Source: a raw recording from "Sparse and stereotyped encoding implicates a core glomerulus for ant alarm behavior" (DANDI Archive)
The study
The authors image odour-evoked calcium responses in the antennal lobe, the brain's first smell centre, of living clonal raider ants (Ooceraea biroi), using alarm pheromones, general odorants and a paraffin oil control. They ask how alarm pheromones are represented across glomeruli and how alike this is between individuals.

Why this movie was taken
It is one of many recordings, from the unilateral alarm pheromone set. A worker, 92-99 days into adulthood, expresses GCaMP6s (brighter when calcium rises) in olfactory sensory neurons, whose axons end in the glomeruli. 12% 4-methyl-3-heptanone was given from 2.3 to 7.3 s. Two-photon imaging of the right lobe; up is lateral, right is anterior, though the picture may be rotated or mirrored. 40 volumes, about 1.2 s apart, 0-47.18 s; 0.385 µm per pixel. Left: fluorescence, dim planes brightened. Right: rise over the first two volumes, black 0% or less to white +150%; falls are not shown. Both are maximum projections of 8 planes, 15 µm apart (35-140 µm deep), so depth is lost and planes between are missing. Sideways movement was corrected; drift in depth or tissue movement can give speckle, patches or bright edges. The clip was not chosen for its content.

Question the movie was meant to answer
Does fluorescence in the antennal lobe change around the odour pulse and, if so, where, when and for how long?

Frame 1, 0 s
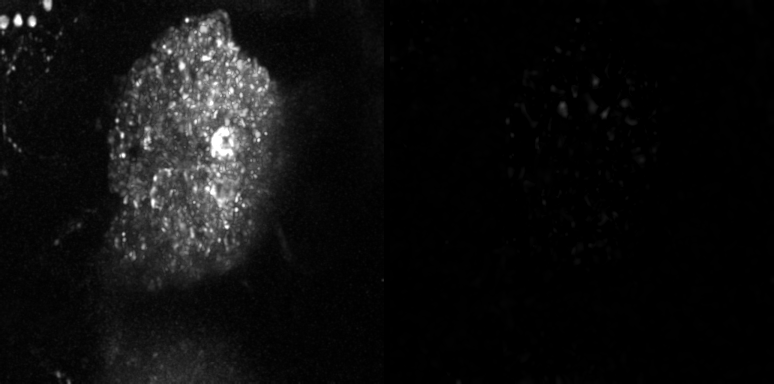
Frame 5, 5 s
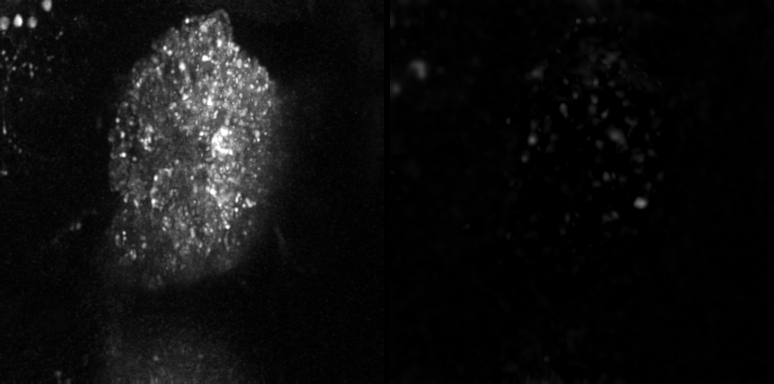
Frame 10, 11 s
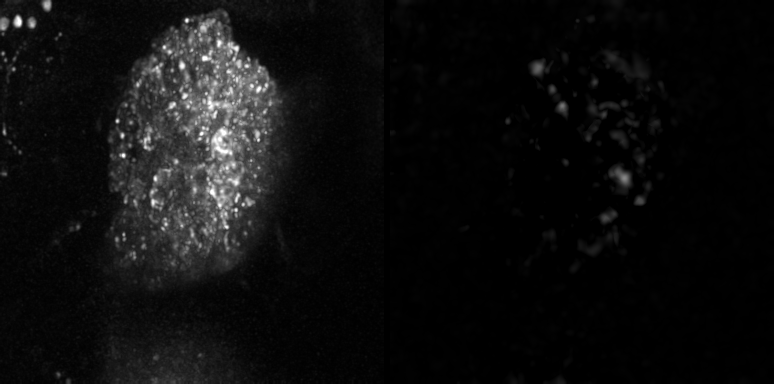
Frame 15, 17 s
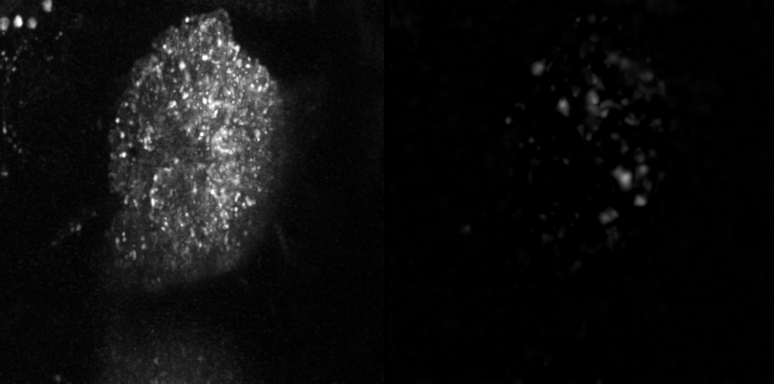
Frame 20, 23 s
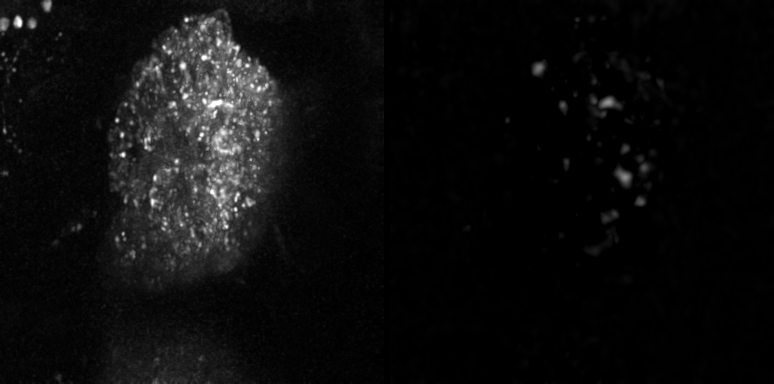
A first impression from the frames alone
A labelled process outside the lobe flashes at stimulus time, before any lobe response is clear. Seen: two beads brighten in place within one volume at 5 s and fade over about 4 s, while neighbouring beads keep their positions; the lobe domain starts about one volume later. The notes report a matching rise in two other trials on this ant. Known: insect olfactory sensory somata lie in the antenna and their axons normally end in glomeruli, so a labelled process outside the lobe is unexpected. Inference: it could be a sensory axon with another target, a mechanosensory or other neuron expressing the driver, or a neuromodulatory fibre. The brief on-type time course, which starts fading while odour is still on, would suit airflow or stimulus onset. The background does not predict it.

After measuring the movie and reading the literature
Fibres outside the ant's smell centre flash briefly
Around the time an alarm scent was given, a few beads on fine labelled fibres outside the ant's smell centre lit up for a few seconds, in all three recordings of this ant and clearly in one of three other ants, but with no scent-free control we cannot say what set them off or what the fibres are.

What could not be tested comes first. No paraffin, air-only or unstimulated movie was available, so odour cannot be separated from air switching or from arousal of the ant. Single planes and stains were not available either, so the fibres have no identity. The source paper could not be read.

In this line GCaMP6s should lie in olfactory sensory neurons, whose axons normally end in glomeruli. Yet thin beaded fibres lie posterolateral to the lobe, and a few of their beads do flash. Here two clusters rise four- to fivefold (local maximum) at frame 5, about 2.5 s after nominal odour onset, and decay over about 3 s. None of 10 neighbouring beads rises. A mask drawn from this movie alone finds the same rise in both other trials of this ant, 13.6 and 14.1 units, against at most 0.91 in random placements. In another ant 8 beads rise together at the same frame while round bodies and neighbouring beads stay near their starting brightness. The total is 4 of 6 movies, 2 of 4 ants.

Evidence against is real. In two of this ant's movies round bodies and neighbours dim at the same time, so some depth drift occurred, and in the third a small later rise looks like movement. In rec_15999756 two later events elsewhere are larger than that at frame 5. The third ant moved too much to read. The fourth, given isopropanol, rose weakly near onset and more strongly after the odour ended. Projection with missing planes leaves room for stimulus-timed focus changes; I give that 15%.

The first account needs two corrections. The edge bead is not later. And the fibres do not precede the lobe: 4 of 12 lobe sites here reach half-maximum by frame 5, and in two other movies 6 and 5 of 12 do so by frame 4. What sets the fibres apart is their early fade, while lobe domains stay bright.

Inference: off-target reporter in central neurons is the leading guess, since markers beside an orco-QF2 driver gave such labelling in Aedes and this line carries ie1-DsRed. Orco axons outside the lobe, known in mosquitoes and in ant larvae by other routes, remain possible. The nearest paper opened, PMC11265976, uses the same line and rig; the passages found treat only glomeruli. What is left as new is the activity of these fibres around stimulus delivery, in two ants. Paraffin and air-only trials, raw planes and tracing would decide it.

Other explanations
1. Stimulus-timed tissue movement bringing fibres into focus. For: dimming of neighbours and round bodies in two ant A movies, and a movement-like second rise in the third. Against: neighbour beads fall gradually and do not dip and recover with the beads; rec_16000119 and ant B show the rise with round bodies at 1.00-1.01 and no darkening; same beads in 3 of 3 trials. About 15%.
2. Reporter in central neurons through driver or marker background. For: ie1-DsRed sits in the same transgene; in Aedes, 3xP3 markers beside orco-QF2 gave spurious central-brain labelling; round bright bodies nearby might be somata (no fibre traced to one). Against: different marker and species; no stain. About 50%.
3. Orco sensory axons ending outside the lobe. For: orco+ axons reach the subesophageal zone in Aedes and pass through the subesophageal ganglion in O. biroi larvae. Against: position is posterolateral, route not traced. About 20%.
4. Spontaneous activity coinciding with the stimulus. For: other outside-lobe places brighten without a stimulus (rec_15999756 frames 21 and 36; ant D frame 28 and 33-34). Against: same frame in 4 movies; ant A's beads later reach only 11-15 against 40-48. About 10%.

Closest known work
Nearest opened: PMC11265976 (passages read), same group, transgenic line and rig. Same: preparation, odour, 400 mL/min air rerouted through a vial beside a 200 mL/min carrier. Differs: the passages found concern lobe glomeruli; none describes active fibres outside. It also says each ant was first confirmed to have constant baseline fluorescence under paraffin oil, which, if these fibres were included, would speak against pure airflow; it does not say that they were. What is left as new: the activity of outside-lobe fibres around stimulus delivery.
PMC11917485 (passages read): Aedes orco-QF2; spurious central labelling from markers, and orco+ axons in the subesophageal zone. Anatomy of such fibres, not their activity.
PMC13692247 (passages read): O. biroi larvae; Orco-associated mouthpart axons run through the subesophageal ganglion to the deutocerebrum. Larval anatomy.
PMC9020824 (passages read): Drosophila knock-ins; Ir25a and Ir76b label the subesophageal zone, a UAS-GFP control leaks weakly there. Anatomy.
PMC13733831 (short text searched, no match): spontaneous activity in developing ant sensory neurons.
PMC5063964 (not opened; abstract only): Anopheles Orco axons from the labella to the suboesophageal zone.

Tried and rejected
Could projection or processing have made it? Partly possible. The left panel brightens dim planes up to 5-fold before a maximum projection of 8 of 33 planes, so fibres in missing planes could move in, and absolute amplitudes are unreliable. The right panel, computed per plane before projection, also rises (mask mean 46, 41, 52 at frame 5 in the three ant A trials), so maximum-picking across planes alone does not explain it, but depth movement within a plane could. No time averaging was used, and no trial is spliced as far as was seen.
Rejected: display noise; drift as the whole account; 'precedes the lobe' as a general claim. Whole-field percentile traces were dropped as contaminated by moving round bodies. First-pass masks were chosen on the frame 5-6 rise, so the held-out mask test was added. A check's count for ant D used a stricter threshold (23 px at frame 5) than a check (85 px). Ant C's control area rose too (44 px at frame 5), so it was set aside.

